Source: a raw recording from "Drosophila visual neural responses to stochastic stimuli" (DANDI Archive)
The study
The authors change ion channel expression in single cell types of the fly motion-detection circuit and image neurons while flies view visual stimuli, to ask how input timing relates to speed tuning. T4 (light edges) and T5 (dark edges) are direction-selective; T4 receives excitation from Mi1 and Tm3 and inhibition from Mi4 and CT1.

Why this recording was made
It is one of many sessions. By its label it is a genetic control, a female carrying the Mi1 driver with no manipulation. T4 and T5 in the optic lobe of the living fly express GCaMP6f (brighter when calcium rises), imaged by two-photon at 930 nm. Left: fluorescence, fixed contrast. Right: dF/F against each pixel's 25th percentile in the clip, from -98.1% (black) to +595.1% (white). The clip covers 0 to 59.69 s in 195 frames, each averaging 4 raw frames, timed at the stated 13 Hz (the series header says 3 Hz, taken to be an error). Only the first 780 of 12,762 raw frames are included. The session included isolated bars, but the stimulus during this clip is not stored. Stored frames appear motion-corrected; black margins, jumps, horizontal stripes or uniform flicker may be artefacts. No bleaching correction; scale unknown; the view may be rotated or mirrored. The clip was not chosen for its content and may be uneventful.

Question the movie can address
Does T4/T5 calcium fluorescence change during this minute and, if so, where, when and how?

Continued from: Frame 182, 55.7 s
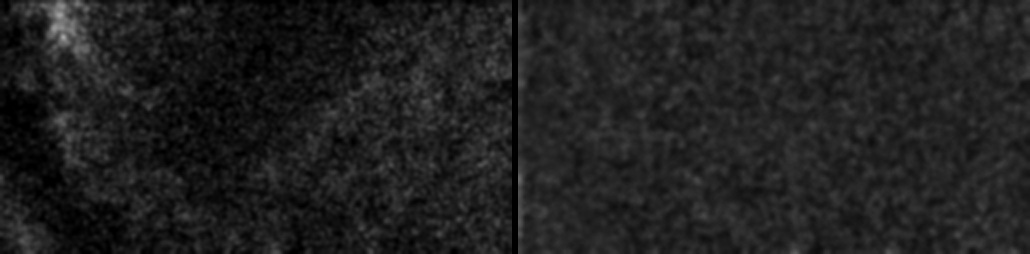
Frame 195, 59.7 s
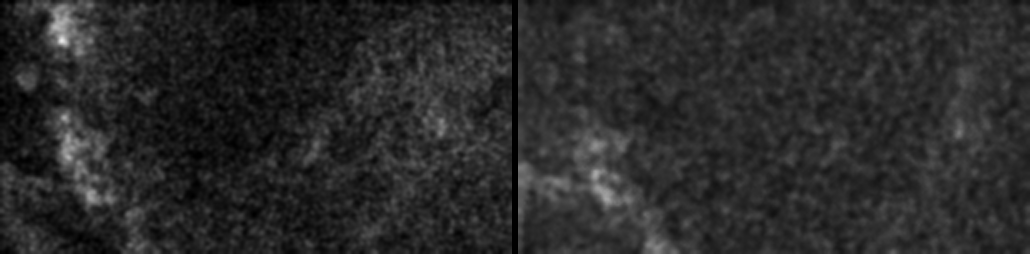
T4 or T5 arbors in the broad region far from the dark gap rest until at least 56.6 s, then respond before the strip does. At 56.9 s a few puncta brighten. By 57.8 s calcium is high along a long oblique band and a shorter, roughly parallel one nearer the dimmer zone. Both hold nearly the same place at 58.5 s, so calcium entry is probably sustained or repeated. Their co-activation fits two layers, or two arbor sets sharing a stimulus, better than one group recruited in sequence.

Both bands fade by 59.1 to 59.4 s. At 59.7 s the strip's middle and far stretches carry the response, while its bright end stays in place with little dF/F. Signal also reaches across the gap, as it did at 11.1 s, so faintly labelled arbors there probably respond too.

Paired bands, then strip, with background light rising: this repeats 8.3 to 11.1 s in the same arbors, about 48.6 s later. In between came a second front in the same direction and two in reverse. Light and dark edges in two directions, about 12 s apart, would make such a cycle, but the stimulus record is needed. The clip ends mid-response.

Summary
T4 and T5 neurons combine inputs from neighbouring points in visual space. From other work, they depolarise most to one motion direction; calcium then enters and GCaMP6f brightens. Here, their arbors mostly rested, with five episodes of calcium entry beginning near 8.3, 21.8, 32.9, 45.8 and 56.9 s.

In four complete episodes a calcium front crossed the neuropil in about 2.2 s at a steady pace. The first two ran from the strip beside the dark gap to the broad region opposite (11.1 to 13.3 s and 23.4 to 25.6 s). The next two ran the other way (33.8 to 36.0 s and 46.1 to 48.3 s). Before the first front, paired bands lit the broad region; before the second, a border strand; after the third, a compact group at 37.2 s. The fifth episode repeated the first about 48.6 s later and was cut off as the strip responded. Calcium cleared within about a second or two behind each front.

Background light rose in the first, third and fifth episodes and fell in the second and fourth, by the same amount in tissue and empty gap. Light edges driving T4 and dark edges driving T5, each in two directions, are the likely cause. T4/T5 terminals are retinotopic (PMC8769539), so a moving edge should recruit them in order.

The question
Yes: T4/T5 calcium fluorescence changes during this minute, in brief fronts that travel across the labelled neuropil, separated by rest. Compare rest at 0.0 s with the front in the strip at 23.7 s, in the dimmer zone at 24.3 s and in the broad region at 25.5 s, then the reverse at 34.2, 35.1 and 35.7 s. The long uniform rise in dF/F, from about 13 to 22 s and again from 36 to 45 s, is added light, not calcium. Displaced or mixed frames, notably at 12.6, 24.3 and 47.1 s, blur single arbors but do not break the steady travel. The recording cannot identify layers or measure direction tuning, and without a stimulus record the edges, and the assignment to T4 or T5, remain inferred.

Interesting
The fronts reverse direction between the second and third episodes. Retinotopic recruitment by moving edges is likely, with fairly high confidence: three other control flies from the dataset show fronts in the same two-and-two order at similar times. Aligning the fronts with the stimulus record would test it, and changing edge speed should rescale them.

The two fronts that came as light fell share many fine arbors in the strip although they travelled in opposite directions, while the two that came as light rose share few. Opposite preferred directions should occupy different layers, so this is unexpected. Layers may overlap in this plane, or some cells may be weakly selective; I am unsure. Imaging the same plane at several depths with edges in each direction would decide.

The largest frame displacements accompany the fronts, while resting landmarks barely move in undisplaced frames. Registration locking onto newly active arbors is more likely than brain movement, but this is a moderate inference. Re-registering raw frames to a calcium-independent marker while filming behaviour would distinguish them.

